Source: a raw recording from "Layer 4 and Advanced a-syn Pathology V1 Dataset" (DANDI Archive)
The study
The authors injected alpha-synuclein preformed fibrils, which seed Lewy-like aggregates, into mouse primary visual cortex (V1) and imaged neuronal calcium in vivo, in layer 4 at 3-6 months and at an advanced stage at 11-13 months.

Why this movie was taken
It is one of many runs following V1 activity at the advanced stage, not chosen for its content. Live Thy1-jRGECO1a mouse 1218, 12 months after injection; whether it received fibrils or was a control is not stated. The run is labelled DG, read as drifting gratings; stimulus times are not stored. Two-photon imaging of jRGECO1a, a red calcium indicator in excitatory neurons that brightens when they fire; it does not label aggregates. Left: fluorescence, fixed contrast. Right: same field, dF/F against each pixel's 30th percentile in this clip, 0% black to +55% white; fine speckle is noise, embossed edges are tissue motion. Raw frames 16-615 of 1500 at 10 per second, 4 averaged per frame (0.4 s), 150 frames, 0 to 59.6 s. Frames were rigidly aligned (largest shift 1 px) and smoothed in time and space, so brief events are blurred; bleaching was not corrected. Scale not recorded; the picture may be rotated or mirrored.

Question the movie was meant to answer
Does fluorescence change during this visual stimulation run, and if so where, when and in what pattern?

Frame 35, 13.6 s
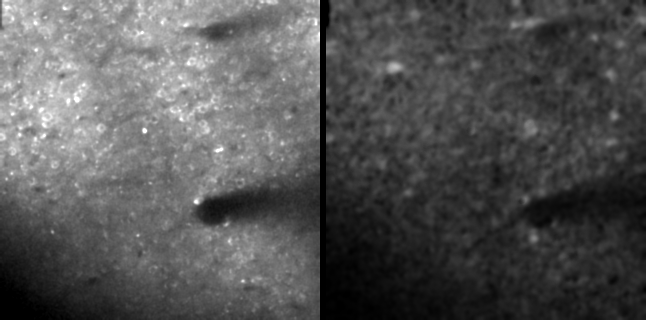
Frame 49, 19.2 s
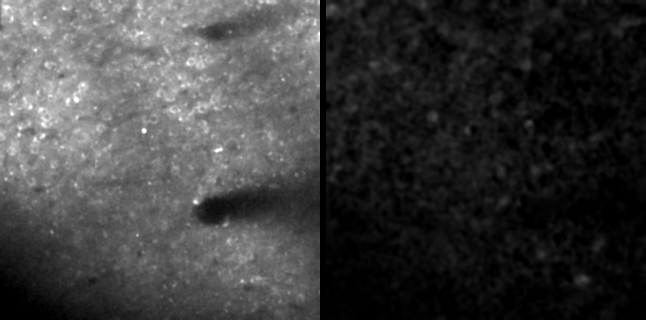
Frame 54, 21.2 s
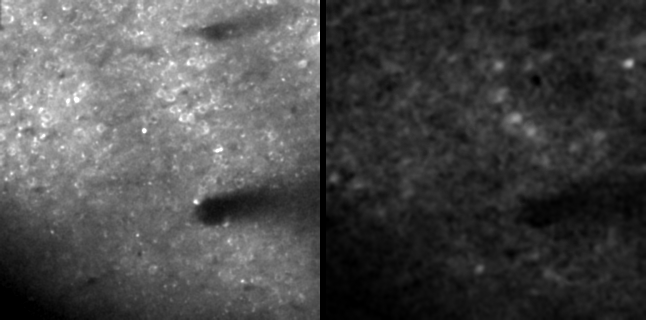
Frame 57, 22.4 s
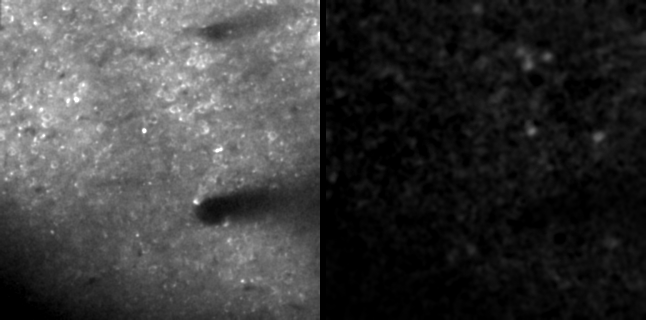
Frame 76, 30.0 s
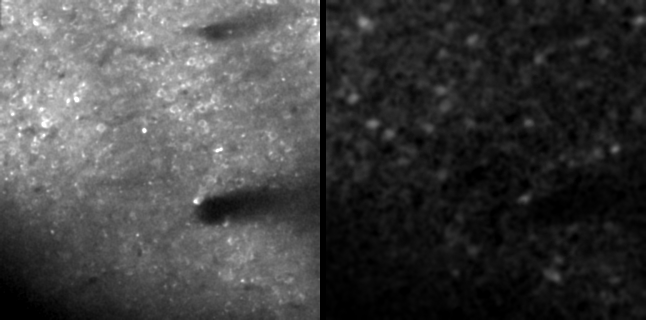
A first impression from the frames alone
A micro-cluster of neighbouring neurons re-forms about 36 s apart, perhaps with the same distant partner. Frames: adjacent somata light together at 18.4 s, at 54.0-54.4 s (the clearest, about three cells) and at 57.2-57.6 s. By eye they occupy the same place. Weaker signals sit there at 16.8 s, and one cell sits there at 13.6 s. A soma in the upper-central tissue is faintly raised at 18.4 s and reaches the ceiling at 54.4 s, and it seems to be the top member of the diagonal group at 21.2 s. The notes never linked these events. Known: mouse V1 orientation tuning is largely intermixed, although nearby and clonally related neurons can share input or tuning. Inference: this could be a small recurrently connected ensemble, a repeated stimulus, or local hyperexcitability. Few events were seen, and neuropil contamination or one cell spilling over its neighbours could exaggerate the co-activity.

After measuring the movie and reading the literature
Neighbouring neurons fire together, but the membership changes
Three almost touching nerve cells in the visual cortex flashed together in one of four moments examined; at the other three moments the same small spot lit up in a different pattern, so a fixed little group firing again is not supported.

Two limits come first: stimulus times and the full 10 Hz recording are not available, so neither a stimulus-locked nor a long coactivity test could be run; and the group shuffle test cannot detect one special group (0 of 12 with one planted triplet; 12 of 12 with three).

The reader saw a tight group light together near 18, 54 and 57 s in mouse V1 and proposed that one micro-cluster re-forms, perhaps with a distant partner.

One event is as described. At 54.0 s three soma-sized spots, A, B and C, about 10-16 px apart, rise by 35-48% over local neuropil, against a noise MAD of 2.7%. Lateral motion never exceeds 0.35 px.

That full pattern occurs in 1 of 4 windows. At 17.2-17.6 s a lower spot fires with weak A. At 57.2-57.6 s a lower spot fires with D, between A and B. Planting A+C or A+B+C in quiet frames did not reproduce 57 s; planting D+C did. At 18.4 s the upper spot is a mixture of A and D. D-like events without C occur near 8.8, 13.6 and 36.4 s, and B has one clear event. Even the lower spot moves 1.7 px between 17 and 54 s, beyond fit error, so it may be two cells or a small focus change.

Four groups of three or more adjacent coactive cells were seen against 2.7 in time-shuffled events (p=0.26); none of five other movies shows a clear excess (lowest p=0.056). Coactive pairs are mildly in excess at short range here and in two others. Correlation is raised within about one soma width and near zero at 10-16 px. Against my reading, A with C and A with E correlate strongly, on two events picked afterwards, and factorisation never isolates B or places A at 17 s among its top times.

The partner E peaks at 54.4 s, is weak at 17.6-18.4 s (3 px off) and silent at 57.2 s.

Processing matters: 0.4 s averaging and 1-2-1 smoothing could merge cells firing up to about a second apart into one event, and the right panel's 2-px blur fuses neighbours, which helps different subsets look like one cluster. It would not move D's centre; a single plane cannot exclude axial effects.

Best reading (inference): ordinary V1 activity in densely packed cells with changing subsets. The nearest opened paper reports weak spatial clustering of tuning in V1; stable and transient ensembles are also known. Fibril effects are untested, since treatment is not stated. No source paper was found.

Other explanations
(1) A fixed micro-ensemble of the same three cells plus E: about 3%. For: A, C and E are all raised at 17-18 s and 54 s. Against: B has one clear event, D replaces A and B at 57 s, E is silent at 57.2 s, and C and E are displaced by 1.7 and 3 px between 17 and 54 s.

(2) A repeated stimulus driving a loosely shared local population: about 12%; it can coexist with changing membership. For: the population outside the patch at 54.0 s resembles 57.4 s (r=0.40) and 18.4 s (0.31). Against: 0.08 with 17.6 s; 12 windows match better than 18.4 s; lag 36.4 s is unremarkable (0.055, mean 0.038, SD 0.044). Needs stimulus times.

(3) Local hyperexcitability from fibrils: about 2%. Treatment unknown; no excess of groups.

(4) Small axial movement changing which part of the same cells is seen, so D is A or B displaced: about 5%. For: C's 1.7-px shift and the lower background similarity at 17.6 s. Against: lateral shift at most 0.35 px, and background similarity is 0.965-0.968 at 57 s and 0.958 at 54 s, so focus looks alike in the two windows that differ most.

(5) Neuropil or one cell spilling over: rejected for 54.0 s, where three resolved peaks remain; likely contributes to correlation of pairs under 10 px.

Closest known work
Nearest opened: PMC4974656 (passages): tuning similarity in mouse V1 falls with distance, length constant about 38 µm. Same: nearby pyramidal cells can share drive. Differs: a population statistic with known stimuli; here a few events, no scale, no stimulus times. Nothing firm is left as new here.
- PMC5078743 (passages opened): similarly tuned cells weakly clustered within V1 minicolumns. Differs in the same way.
- PMC8376248 (passages opened): V1 ensembles found by circular-shift coactivity, some stable and some transient. Its ensembles are not defined by touching cells.
- PMC8643497 (passages opened): after striatal PFFs, S1 neurons are hyperactive and more correlated during whisking, not in stationary epochs. Differs: region, injection site, no micro-clusters in the passages read.
- PMC11785254 (passages opened): cortical hyperexcitability and spike coherence after PFFs; not V1, no micro-clusters in the passages read.
- PMC5823956 (not opened; abstract): out-of-focus light from neuropil and other cells contaminates ROI signals.

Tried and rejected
- Could not be run: the full 1500-frame, 10 Hz test and any stimulus-locked test (data not available).
- Frame duplication and lateral motion: rejected, with a planted-shift control.
- D as a misfit of A+C or A+B+C: rejected for 57 s by planting those scenes in 75 quiet frames; 18.4 s remains a mixture. At weak equal amplitudes (0.2 each) the two-blob fit position alone is unreliable (x 63-79), so the residual ratio is the evidence.
- C's y shift as fit error: rejected.
- A repeated-stimulus period: no dominant period and no 36 s peak.
- Same-field retest in rec_16238588: patch lies outside.
- Group shuffle test: cannot detect a single extra group.

